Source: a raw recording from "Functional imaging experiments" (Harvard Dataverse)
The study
The authors image mushroom body output neurons (MBON03, MBON04 or MBON22) in 27 tethered flies, apparently single- or group-housed, in five 5-minute trials: usually alone, with a second fly out of sight, when it is let in, and 1 and 2 h later.

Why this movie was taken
It is the first trial, the control, of one fly inferred to be single-housed: alone, 10 min after mounting. An adult female Drosophila is head-fixed on an air-supported ball; neurites of MBON22 (MBON-calyx) express GCaMP6s and tdTomato. Single-plane two-photon imaging; three panels of one field. Top, green: GCaMP6s (calcium). Middle: GCaMP6s dF/F, black (0 or less) through purple and orange to pale yellow (3.5 or more); F0 is each pixel's 20th percentile in this movie, with dim pixels damped. Bottom, magenta: tdTomato, calcium-insensitive marker. 0.386 µm/pixel; 300 frames, 1.00 s apart, each the mean of 8 raw frames. Aligned on tdTomato and smoothed; edges filled by reflection. Focal drift, deformation and bleaching are uncorrected, so changes shared with tdTomato may not be calcium. No timed stimulus; walking is not shown. The authors excluded the first minute from analysis.

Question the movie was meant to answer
What does calcium in MBON22 neurites do over five minutes while the fly is alone, and does any change also appear in tdTomato?

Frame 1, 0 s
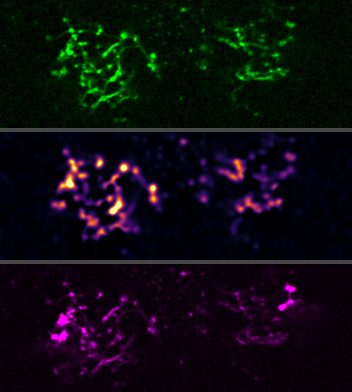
MBON22 is an output neuron of the mushroom body. Its dendrites lie in the calyx, where projection neurons deliver sensory, largely olfactory, input to Kenyon cells, as well as in the pedunculus and lateral horn, and its terminals reach the crepine on both sides of the brain [PMC4273437]. The two sparse, beaded arbors sit only about 60 µm apart, so they are probably these bilateral terminals flanking the midline rather than the two calyces. When synaptic input or spiking depolarises the neuron, calcium enters and GCaMP6s brightens, then fades over a second or more, so these one-second averages report bouts of activity rather than single spikes. With the fly alone, the trial probes this ongoing activity before any social encounter.

The neurites start well above their own low reference: varicosities in the larger arbor reach the top of the dF/F range, while the other arbor and the connecting thin branches rise more moderately. An elevated state shared by both arbors suggests that calcium is high, perhaps from arousal after mounting, though this is a guess. tdTomato outlines much of the same tree, but its brightest clumps at the outer edges are not matched by equally dominant GCaMP6s, so the two signals are not simply proportional. One frame cannot exclude later bleaching or focal drift as the reason this moment exceeds F0; a GCaMP6s fall with steady tdTomato would favour a change in the indicator or its calcium. It also falls in the minute the authors excluded.

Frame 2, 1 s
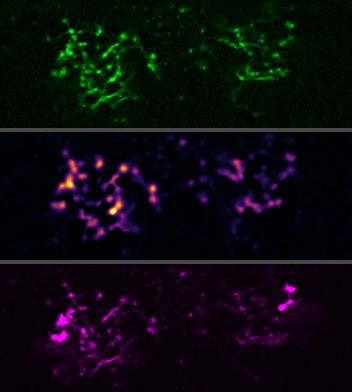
MBON22's GCaMP6s is already subsiding from the state in which the trial began. It drops by about a fifth in both arbors within this second: varicosities that were at the top of the dF/F range fall below it, the lower branches of the larger arbor and the opposite arbor fade as well, and only a few spots in the larger arbor stay near maximal. tdTomato loses only about 6-7% and keeps its outline, so focal drift or movement is a poor explanation for so broad a fall.

The start of scanning is probably what sets it off, because this fly's four other trials begin with a similar fall. A loss of calcium could do this, if the laser's light or heat quiets MBON22's input and calcium is then pumped out while GCaMP6s releases it slowly. GCaMP6s can also dim by itself as the laser comes on, without tdTomato following; a rebound during continued scanning would argue against that. Either way, the decline spans both arbors rather than single synapses, and it is not evidence of a spontaneous event.

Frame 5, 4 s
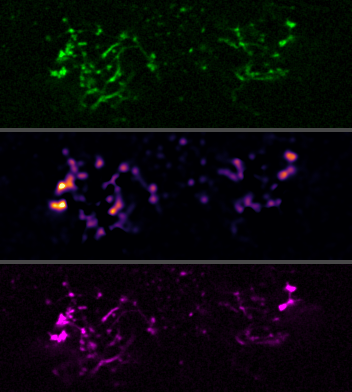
MBON22's calcium signal no longer moves as one: the outer clumps gain GCaMP6s in both hemispheres while most inner branches keep fading, losing a further quarter or more between 1 and 4 s. The decline pauses at 2 s, when a few inner varicosities of the larger arbor brighten, then fall within the next second. From 3 s the outer clumps climb, reaching the top of the dF/F range in the larger arbor and rising less in the other.

This weakens the earlier idea of a single drop in whole-neuron drive, and uniform dimming of GCaMP6s by the laser cannot explain the rise. Probably the clumps are a separate compartment, or processes of another labelled cell, with its own input or slower calcium clearance. In the same fly's other trials the clumps also hold up better than the inner branches during the first seconds of scanning, and in some they rise. Their symmetry suggests a shared, brain-wide influence.

tdTomato stays similar overall. It saturates the display in the middle of these clumps, but in their unsaturated parts in the opposite arbor it slips by a few percent while GCaMP6s rises by more than half, so focus is a poor explanation there. In the larger arbor the rise is confined to the saturated part, where a small focal gain could still be hidden.

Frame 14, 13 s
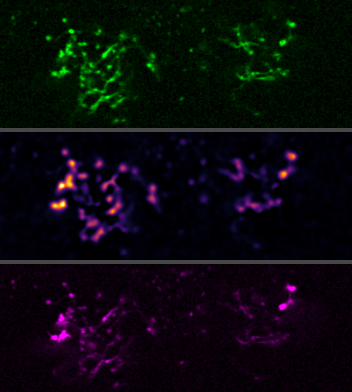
MBON22's inner branches stay at their low until about 10 s and then recover: between 11 and 13 s GCaMP6s rises by about a quarter to a third in both arbors while tdTomato does not brighten. The earlier fall is therefore not permanent dimming of the indicator by the laser. Returning calcium is the likeliest cause, as tonic input or firing resumes after the disturbance at scan onset; this fly's other trials also recover within the first 10-20 s, so it is probably part of the same response rather than a spontaneous bout.

Focus changes too and decides which branches show it best. Around 6-7 s the outer clumps dim in both hemispheres while medial varicosities brighten, and by 8 s this has reversed. From 9 to 13 s a looped outline emerges in the lower branches of the larger arbor, and isolated medial and lateral spots brighten in both markers. Calcium cannot brighten tdTomato, so these shared appearances favour a small axial movement or tilt of the brain. It cannot account for the overall rise, because tdTomato across the same inner branches ends slightly lower than at 8 s.

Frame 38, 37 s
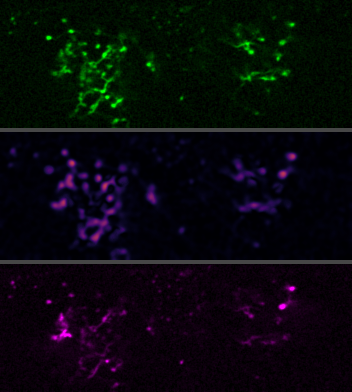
MBON22 completes its recovery and stays in a sustained, elevated GCaMP6s state until at least 33 s, with no discrete bout. The high phase climbs a further tenth or so to 25 s, when tdTomato is nearly unchanged and shows much the same pattern as at 4 s, so most of the rise since then is GCaMP6s-specific. It then drifts back, while the varicosities keep their rank order. A plateau this long outlasts single GCaMP6s transients, so it could reflect tonic firing or steady input, although better focus than when F0 was set also inflates its dF/F.

The drop in dF/F by 37 s is not evidence of calcium clearance. From 33 s, GCaMP6s in the inner branches loses only 0-7%, less than the 12-15% lost by tdTomato. tdTomato loses much of the thin branch toward the midline and some fine twigs in both arbors, while beads in the lower branches and an isolated medial spot brighten in both markers. Tissue has therefore moved through the focal plane. The outer clumps dim by a quarter to a third in GCaMP6s, but tdTomato there falls by a fifth to a quarter, so they show little more than the same shift.

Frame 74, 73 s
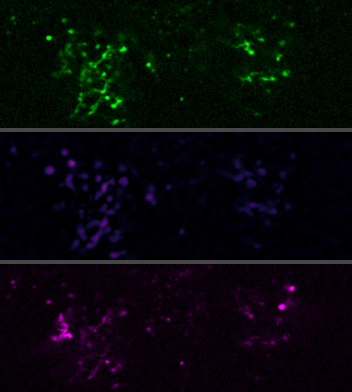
MBON22 leaves its early plateau and fluctuates, with dF/F in both hemispheres rising and falling together: low at 43 and 55 s, higher at 49 s, highest at 67 s, then low again by 73 s, with other brief rises such as one at 56 s. The recovery rules out bleaching as the main cause of the individual swings.

Focus explains them better than shared drive. In the inner branches GCaMP6s itself changes by at most about 16% at each step, and tdTomato changes by a similar amount in the same direction. When most branches brighten at 49 and 67 s, an isolated lateral varicosity weakens, returning at 43, 55 and 73 s, as if the brain rocks between two depths. dF/F makes these modest changes look large because it shows only the part above F0. A small medial spot also emerges in both markers by 73 s.

The outer clumps differ more. Between 37 and 73 s they lose about half their GCaMP6s in both hemispheres, while tdTomato there, now mostly unsaturated, loses only about a tenth. Falling calcium could do this, but the clumps also rise and fall with each rocking, so GCaMP6s-bearing neurites may simply leave focus sooner than the bulk of the tdTomato.

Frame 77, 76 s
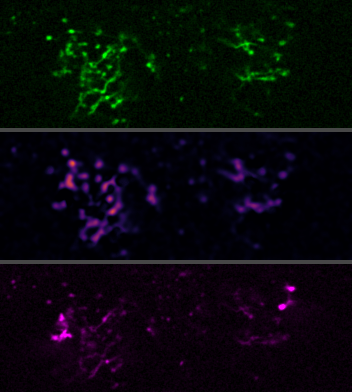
MBON22 shows no clear calcium bout here; its brain shifts between depths. dF/F jumps in both hemispheres within the last second, after a slight rise at 74 s and a dip at 75 s, but GCaMP6s itself gains only about 21% in the larger arbor and 12% in the other, while tdTomato gains 21% and 24%. Calcium cannot brighten tdTomato, so a burst of shared input is not needed. The isolated lateral varicosity and the lowest bead fade as the thin branch toward the midline reappears, the same see-saw as at 49 and 67 s. In tdTomato, the medial spot and several lower beads weaken, while the outer clumps become more compact and bright.

The movement itself is the physiological event. If the fly moved or strained, it could have displaced its brain, though behaviour is not shown, and a small calcium rise could hide inside the shift.

The outer clumps regain about half or more of their GCaMP6s as their tdTomato shape changes and brightens, so their loss by 73 s is weaker evidence of falling calcium.

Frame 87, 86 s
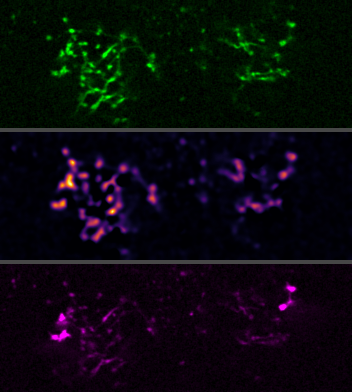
MBON22's inner branches probably go through a real calcium dip here, inside a larger depth swing. dF/F rises at 78 s in both hemispheres and falls to a low at 81 s, but that fall is focal: GCaMP6s loses 7-11% while tdTomato loses 15-17%, with a brighter isolated lateral varicosity and loss of the thin branch toward the midline.

The brain then returns before the calcium signal does. From 81 to 84 s tdTomato in the inner branches regains 6-12%, yet GCaMP6s there stays flat or slips. By 86 s GCaMP6s climbs 15-20%, somewhat more than tdTomato's 13-14%, as that branch reappears and a lower bead and the isolated medial spot fade in both markers. A brief weakening of shared drive, followed by its return, would do this in both hemispheres, though a small tilt cannot be excluded.

The outer clumps behave differently: their GCaMP6s climbs by half or more from 81 to 84 s, well ahead of the inner branches, and rises again by 86 s, while tdTomato there gains much less. Display saturation is partial, so this is moderate support for a compartment or cell with its own dynamics, with better focus still a rival.

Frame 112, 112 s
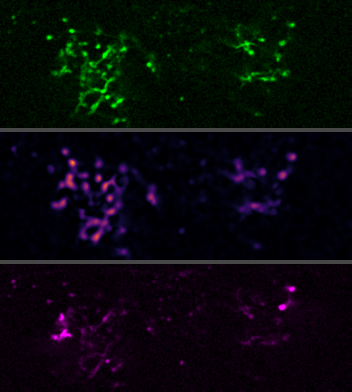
MBON22 completes its rise and stays high until 108 s, with both hemispheres swinging together. By 90 s the inner branches gain about a tenth in GCaMP6s since 86 s while tdTomato slips by 3-4%, so this part is probably calcium returning after the dip at 81-85 s; the outer clumps meanwhile ease. The dip at 95 s and the recovery by 99 s are matched in tdTomato and are mainly focal. From 99 to 104 s tdTomato in the inner branches falls 7-10%, yet GCaMP6s there holds or edges up and the outer clumps gain, and it stays high at the 108 s peak. A modest rise in calcium, probably from recurrent shared input, would hold the signal up like this, but no swing stands out as a discrete bout.

The sharp fall in dF/F by 112 s is depth rather than clearance. GCaMP6s in the inner branches loses 2-10%, tdTomato 10-12%; the thin branch toward the midline fades while the isolated medial spot and a lower bead brighten, as in earlier lows.

The outer clumps lose about 39% of their GCaMP6s by 112 s, two to three times their tdTomato loss. They still keep moderate dF/F, unlike at 73 s, but their tdTomato is also brighter than it was then, so the difference says little about calcium.

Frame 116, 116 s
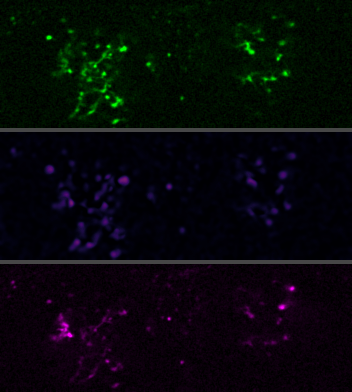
MBON22's dF/F ebbs from 112 to 114 s and then collapses, mainly because its brain shifts through the focal plane. In the slow phase dF/F fades step by step in the inner branches and loop of the larger arbor, and more weakly in the other hemisphere. GCaMP6s itself loses 8-9%, but tdTomato loses 5-6% and the isolated medial and lateral spots brighten, so any weakening of shared drive accounts for only a few percent. The fade stalls at 115 s, when the opposite outer clumps briefly gain GCaMP6s by about a tenth without a tdTomato gain.

The collapse between 115 and 116 s is mostly not calcium clearance. GCaMP6s and tdTomato fall by similar fractions, 13-16% and 11-13%. A second medial spot and a varicosity at the larger arbor's medial edge brighten in both markers, while the loop breaks up and the other arbor's lower branch becomes patchy in tdTomato. The fly may have moved or strained, though behaviour is not shown.

The outer clumps also change shape or dim in tdTomato in both hemispheres as their GCaMP6s falls, so focus clearly affects them too.

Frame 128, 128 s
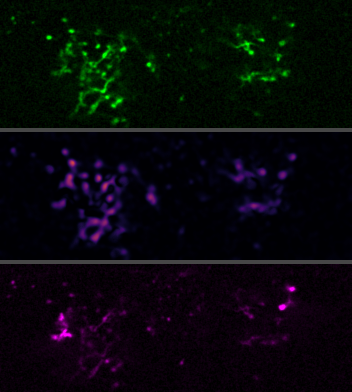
MBON22 remains subdued until about 124 s, then its dF/F climbs in both hemispheres, slightly by 126 s and, after a dip at 127 s, strongly by 128 s. The partial rebound by 118 s, as the loop in the larger arbor fills in again, is probably largely the brain settling back after its jolt.

From 118 to 124 s dF/F drops to a low and wavers there. GCaMP6s loses 5-9% and tdTomato about 4%, so slackening drive and calcium clearance can account for a few percent at most. From 124 to 126 s GCaMP6s in the inner branches regains 11-13% while tdTomato gains 5-8%, leaving room for a small calcium rise. The outer clumps of both hemispheres stay low, although tdTomato there brightens slightly and is mostly unsaturated. This again hints at a compartment with its own calcium dynamics.

The final surge is mainly depth. From 126 to 128 s GCaMP6s gains 5-10% and tdTomato 3-11%. The isolated lateral varicosity, the larger arbor's medial-edge varicosity and a medial spot fade as the loop and the opposite lower branch become more continuous in tdTomato. Renewed shared input is possible but not needed.

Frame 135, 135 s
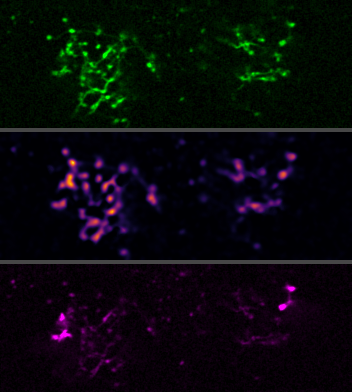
MBON22 shows no clear calcium bout here; its dF/F swings mainly because the brain rocks between depths. dF/F sinks in both hemispheres by 130 s, starts to recover at 131 s, and by 133 s climbs well above its 128 s level, edging higher by 135 s. From 128 to 135 s GCaMP6s in the inner branches ends up 10-14% higher and tdTomato about 11% higher, so renewed shared input is not needed.

Between 131 and 133 s the isolated lateral varicosity fades and the thin branch toward the midline reappears, while a medial spot fades in tdTomato and the outer clumps look more compact and bright. From 133 to 135 s dF/F still grows in several varicosities of the larger arbor, but GCaMP6s gains only 3-5%, matched by 4-7% in tdTomato, so this is no better evidence of calcium.

At 131 s the larger arbor's outer clump already exceeds its 128 s dF/F while inner branches remain below theirs. Over the last second the clumps gain about a quarter in GCaMP6s in both hemispheres, with only 5-6% in tdTomato. That suggests different timing, although uneven focus remains possible.

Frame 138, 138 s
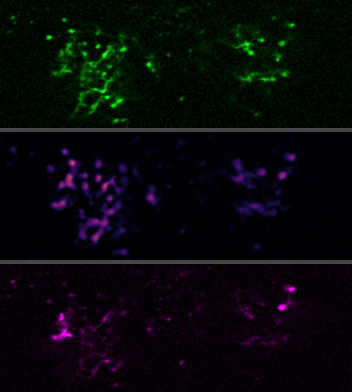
MBON22 shows no separable calcium decline as its high dF/F at 135 s ebbs; the brain changes depth. By 136 s dF/F eases slightly in the brightest varicosities of the larger arbor, but GCaMP6s loses only 2-3% and tdTomato 2-4%, so slackening input is not needed.

By 137 s both hemispheres drop together, GCaMP6s by 6-9% and tdTomato by about 9%. The isolated lateral varicosity returns, the thin branch toward the midline weakens, and the medial spot reappears in tdTomato, so this step is focal. From 137 to 138 s both markers lose another 2-3%. The matched losses show how dF/F exaggerates small changes when neurites sit just above F0.

The outer clumps keep moderate dF/F in both hemispheres while the opposite arbor's inner branches fade more deeply. Although this could fit slower calcium clearance there, uneven focus could do the same, because tdTomato in the clumps also shrinks or dims somewhat.

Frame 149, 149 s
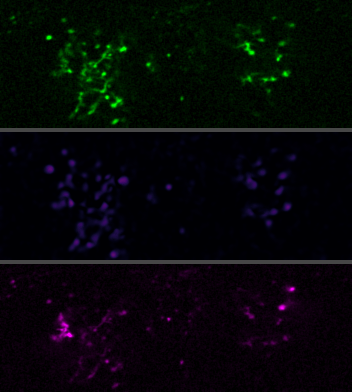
MBON22 holds a moderate dF/F from 138 to about 147 s, then loses most of it in both hemispheres by 149 s, mainly because its brain shifts depth again. During the plateau dF/F wavers, with small highs at 140 and 145 s and a dip at 143 s. Weak, steady input could sustain the level, but the wavering is small depth change: GCaMP6s moves by 2-7% at each step and tdTomato by similar amounts. At 143 s the medial-edge and isolated lateral varicosities gain dF/F as most branches lose it.

The 149 s collapse repeats the jolt at 116 s: GCaMP6s falls 12-19% and tdTomato 15-16%, the second medial spot and the medial-edge varicosity brighten in both markers, the loop breaks up and the opposite lower branch turns patchy. The fly's brain may be returning to a recurring position, perhaps with movement or straining. Some calcium decline may be mixed in, but the outer clumps cannot show it cleanly, because their tdTomato is also reshaped or dimmer.

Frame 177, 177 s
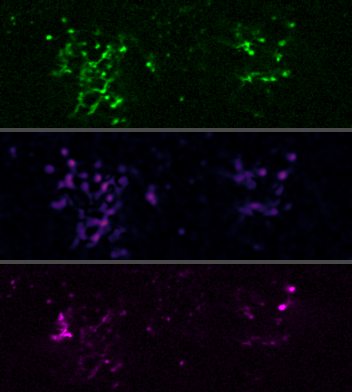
MBON22 shows no clear calcium bout between 149 and 168 s. Its brain goes to the alternative depth repeatedly rather than in one sweep: after the jolt at 149 s it comes most of the way back by 152-153 s, leaves again from 154 to 158 s, returns in part at 161-162 s, dips once more at 164 s and settles by 168 s. GCaMP6s and tdTomato follow each step by similar fractions. At 158 s the inner branches lose nearly all dF/F in both hemispheres, yet the medial-edge varicosity, the second medial spot and the lowest lateral branch tips gain it. The opposite outer clumps dim in tdTomato as the second medial spot stands out, so different tissue is being sampled. Repeated excursions of a few seconds fit bouts of movement or straining better than slow drift, though behaviour is not shown.

The isolated lateral varicosity also fades at 158 s, so its dimming alone does not indicate one direction of movement, as I had assumed.

From 168 to 177 s the recovered level is interrupted by a brief dip at 172-173 s, when GCaMP6s falls about 14% in both arbors and tdTomato 7-8%. A short weakening of shared drive may contribute there, with focus as the other part. Because defocused moments lower F0 in the inner branches, their dF/F probably overstates calcium at other times.

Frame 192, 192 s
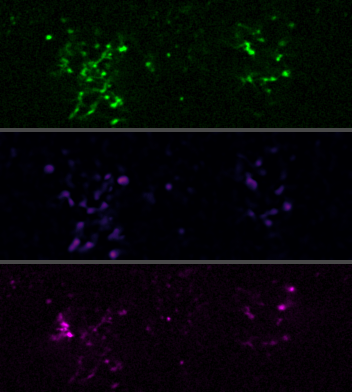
MBON22 shows no clear calcium bout here. Its dF/F falls by 179 s, recovers in part by 182 s, wavers at 185 s, rises to a modest high at 187-189 s and collapses by 192 s. Both main falls repeat the displacement seen at 116 and 149 s: the second medial spot brightens in both markers and the medial-edge varicosity and lower lateral tips gain dF/F while the loop fragments. GCaMP6s loses 11-14% in the inner branches by 192 s and tdTomato 12%, and the outer clumps are also reshaped or dimmer in tdTomato. The brain probably keeps returning to one alternative depth, perhaps as the fly moves or strains.

At matched depth MBON22 is close to steady. From 187 to 189 s tdTomato in the inner branches barely changes and GCaMP6s there slips by only 3-5%, while the outer clumps edge up by a similar amount. Compared with 177 s, the inner branches are about 3% lower in GCaMP6s and 5-6% lower in tdTomato, so their weaker dF/F gives no evidence of reduced drive.

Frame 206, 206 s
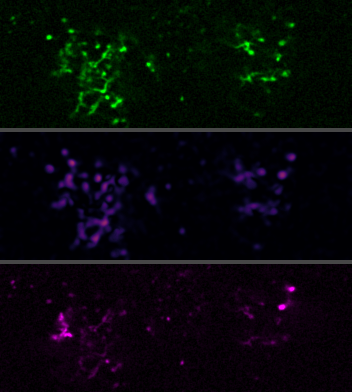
MBON22 shows no clear calcium bout here. Its brain sits at the alternative depth for roughly ten seconds, then returns. By 194 s the inner branches lose almost all GCaMP6s dF/F in both hemispheres, while the medial-edge varicosity and lower lateral tips gain it, and tdTomato shows the opposite outer clumps dimmer. A partial return at 197 s reverses by 199 s, so the brain hovers near this position, as at 158 s, perhaps through sustained posture or strain.

A small calcium change may be visible within the excursion: the medial-edge varicosity and lower tips are weaker at 199 s than at 194 s, with broadly similar tdTomato. Slackening drive could explain this, but so could slightly different depths.

Between 201 and 206 s the loop and inner branches refill and the opposite outer clumps become compact and bright in both markers, while the second medial spot fades, so the recovery is largely focal. Any added calcium rise is modest at most.

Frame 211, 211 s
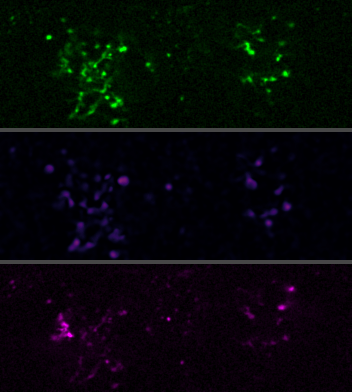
MBON22 shows no clear calcium bout here. Its brain slips back toward the alternative depth without settling there fully. GCaMP6s dF/F falls across most branches in both hemispheres from 206 to 208 s, recovers slightly at 209-210 s and slips again by 211 s. The medial-edge varicosity, the second medial spot and the lower lateral tips hold or gain dF/F, and a lower bead emerges in the opposite arbor. tdTomato shows the loop fragmenting and the opposite lower branch becoming patchy. A uniform loss of drive would not produce such mixed gains and losses.

The opposite outer clumps lose nearly all their dF/F as tdTomato there visibly dims. In the larger arbor's clump, the remaining dF/F lies where reshaped tdTomato is brightest. Focus can therefore account for much of the fall in these clumps. In the inner branches GCaMP6s falls 8-13% by 208 s and tdTomato 15-17%, and even the first step from 206 to 207 s is matched, so there is no sign of a drop in shared drive beyond the shift in depth.

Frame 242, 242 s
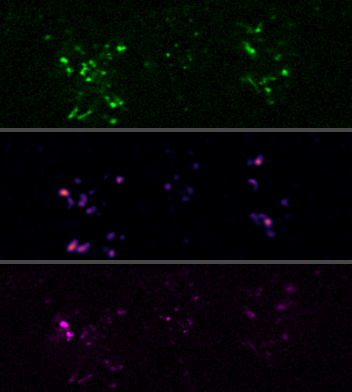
MBON22 shows no clear calcium bout here. Its brain hovers between depths, then moves further into the alternative position. GCaMP6s dF/F spreads slightly across the branches at 216 s, narrows at 221 s, spreads again at 227 s and narrows from 232 s, with a slight reversal at 237 s. By 242 s the loop and many inner branches have lost signal in both hemispheres, while a bead in the larger arbor's outer clump, the lower lateral tips and two opposite beads reach high dF/F.

tdTomato changes with them: the outer bead becomes compact and bright, new puncta appear near the midline in both markers, and the opposite clumps and isolated medial spot dim. These local highs probably reflect tissue whose F0 was set mostly while out of focus, not calcium hotspots. Across the neurites as a whole GCaMP6s falls 21-25% from 237 to 242 s, slightly more than tdTomato's 16-21%, which argues against a general calcium rise. The lower tips follow depth so closely that their weakening at 199 s is poor evidence of slackening drive.

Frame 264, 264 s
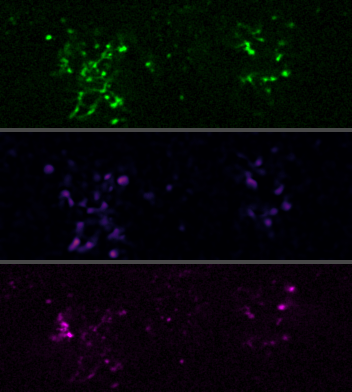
MBON22 shows no discrete calcium bout here; its brain mostly drifts back from the alternative depth, slowly and with pauses. By 246 s the local highs of 242 s fade in both hemispheres, as the larger arbor's outer bead broadens back into a clump in tdTomato. This supports reading those highs as depth effects. After a partial reversal at 249 s, the return continues: by 264 s the isolated lateral varicosity, the isolated medial spot and the compact opposite clumps stand out in tdTomato, while the midline puncta fade.

The best candidate for real calcium is a modest rise from 257 to 260 s. The medial-edge varicosity, the lower tips and the inner branches of both arbors gain dF/F together, although earlier depth shifts drove them in opposite directions, and tdTomato is not broadly brighter. Shared input could do this, but a small tilt remains possible.

By 264 s the lower tips weaken while faint dF/F spreads through the refilling loop, again mainly a matter of focus.

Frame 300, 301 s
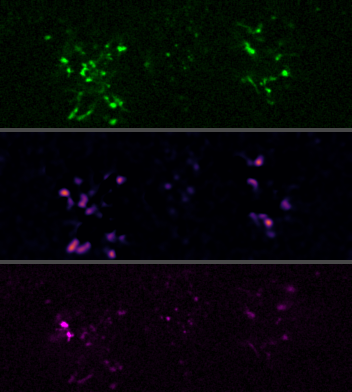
MBON22 ends the trial without a clear calcium bout, while its brain rocks between depths. By 276 s the isolated lateral varicosity nearly vanishes and the refilling loop loses dF/F, as the larger arbor's outer bead, the lower tips and two opposite beads gain it. This partly reverses by 283 s and recurs by 289 s. The shift goes furthest at 291-293 s, eases at 295 s and is strong again at 301 s: in tdTomato the outer bead is compact and bright, midline puncta emerge and the opposite clumps and isolated medial spot dim, so these local highs are largely focal.

The best candidate for higher calcium is 271-274 s. GCaMP6s in the inner branches of both arbors is then 10-17% above its level at most other late moments when tdTomato shows nearly the same pattern and brightness, as somewhat stronger shared drive would produce, though a small tilt could contribute. At 295 s the outer bead, lower tips and opposite beads are low, but they are similarly low at other moments of comparable depth, such as 287 s, so no fall in drive is needed.

Across five minutes alone, modest fluctuations in MBON22's calcium are therefore plausible, but many large dF/F swings accompany tdTomato changes and cannot be read as activity alone.

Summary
MBON22 collects mushroom body activity in the calyx, where olfactory input reaches Kenyon cells, and sends terminals to both sides of the brain [PMC4273437]; the two beaded arbors, about 60 µm apart, are probably these terminals. Depolarisation admits calcium, which brightens GCaMP6s; the signal fades as calcium is cleared. GCaMP6s falls by nearly half in 4-5 s while tdTomato loses about 15%, jumps back at 11-13 s and peaks near 25 s. The early plateau ends after 33 s, then both sides swing together, low at 73 s and high at 86-108 and 135 s. No discrete bout stands out.

Most swings follow the brain's movement through the focal plane. At 116 s it jolts to an alternative depth, recovering partly by 118 s. It returns there at 149 s, repeatedly at 154-164 s and at 192-201 s, and hovers or drifts toward it for much of the time after 208 s, most fully at 242, 292 and 301 s. tdTomato also declines to about a quarter of its starting brightness and GCaMP6s to about half, through bleaching, changing focus or both, so neither is a fixed ruler over minutes.

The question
Partly. After the first minute GCaMP6s in the inner branches rises and falls with tdTomato almost in step (correlation about 0.9), usually by similar fractions. The jump at 76 s, the rise at 133-135 s, the easing at 136 s and the falls at 112, 116, 149 and 192 s all appear in tdTomato. dF/F exaggerates them because it shows only what exceeds a low F0. At 301 s, bright dF/F spots coincide with a different tdTomato pattern, so they are not evidence of activation.

The clearest GCaMP6s-specific change is the fall and recovery in the first 25 s. It lies in the excluded minute, and this fly's other four trials begin with a similar fall, so scan onset probably causes it; the recovery during continued scanning argues against permanent dimming of the indicator. Later candidates for calcium are about 10-20%: a dip at 83-85 s that recovers by 90 s, a high phase at 103-109 s, a rise at 257-260 s and a high level at 271-274 s. Small tilts remain possible. The movie cannot give a reliable five-minute calcium trace or tell why calcium changes.

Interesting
1. MBON22's inner branches dim for several seconds when scanning starts, then recover while scanning continues. Light or heat from the laser may briefly quiet its input, or the indicator itself may respond to light. That it follows scan onset is fairly sure; the cause is a guess. Repeating onsets at different laser powers, and in flies carrying a calcium-insensitive green protein, would separate these.

2. The outer clumps are rich in tdTomato but not equally so in GCaMP6s. They gain GCaMP6s at 1-4 s as inner branches lose it, hold up better than them at the start of the other trials, and recover earlier at 81-84 s. They could be a separate compartment or another labelled cell. The mismatch is sure; distinct calcium dynamics are moderately likely, given partial saturation and focus. Single-cell labelling, unsaturated stacks and depolarisation with high potassium would help.

3. The brain repeatedly returns to a similar alternative depth, and spends more time near it late in the trial. Posture, straining or muscle contraction could cause this, as could slow mounting drift. The two arbors move together, which shared brain motion, shared drive or terminals from the same axons would all produce. The recurrence is fairly sure, its cause a guess. Filming the body and proboscis during volumetric imaging, or immobilising the muscles that move the brain, would separate these.

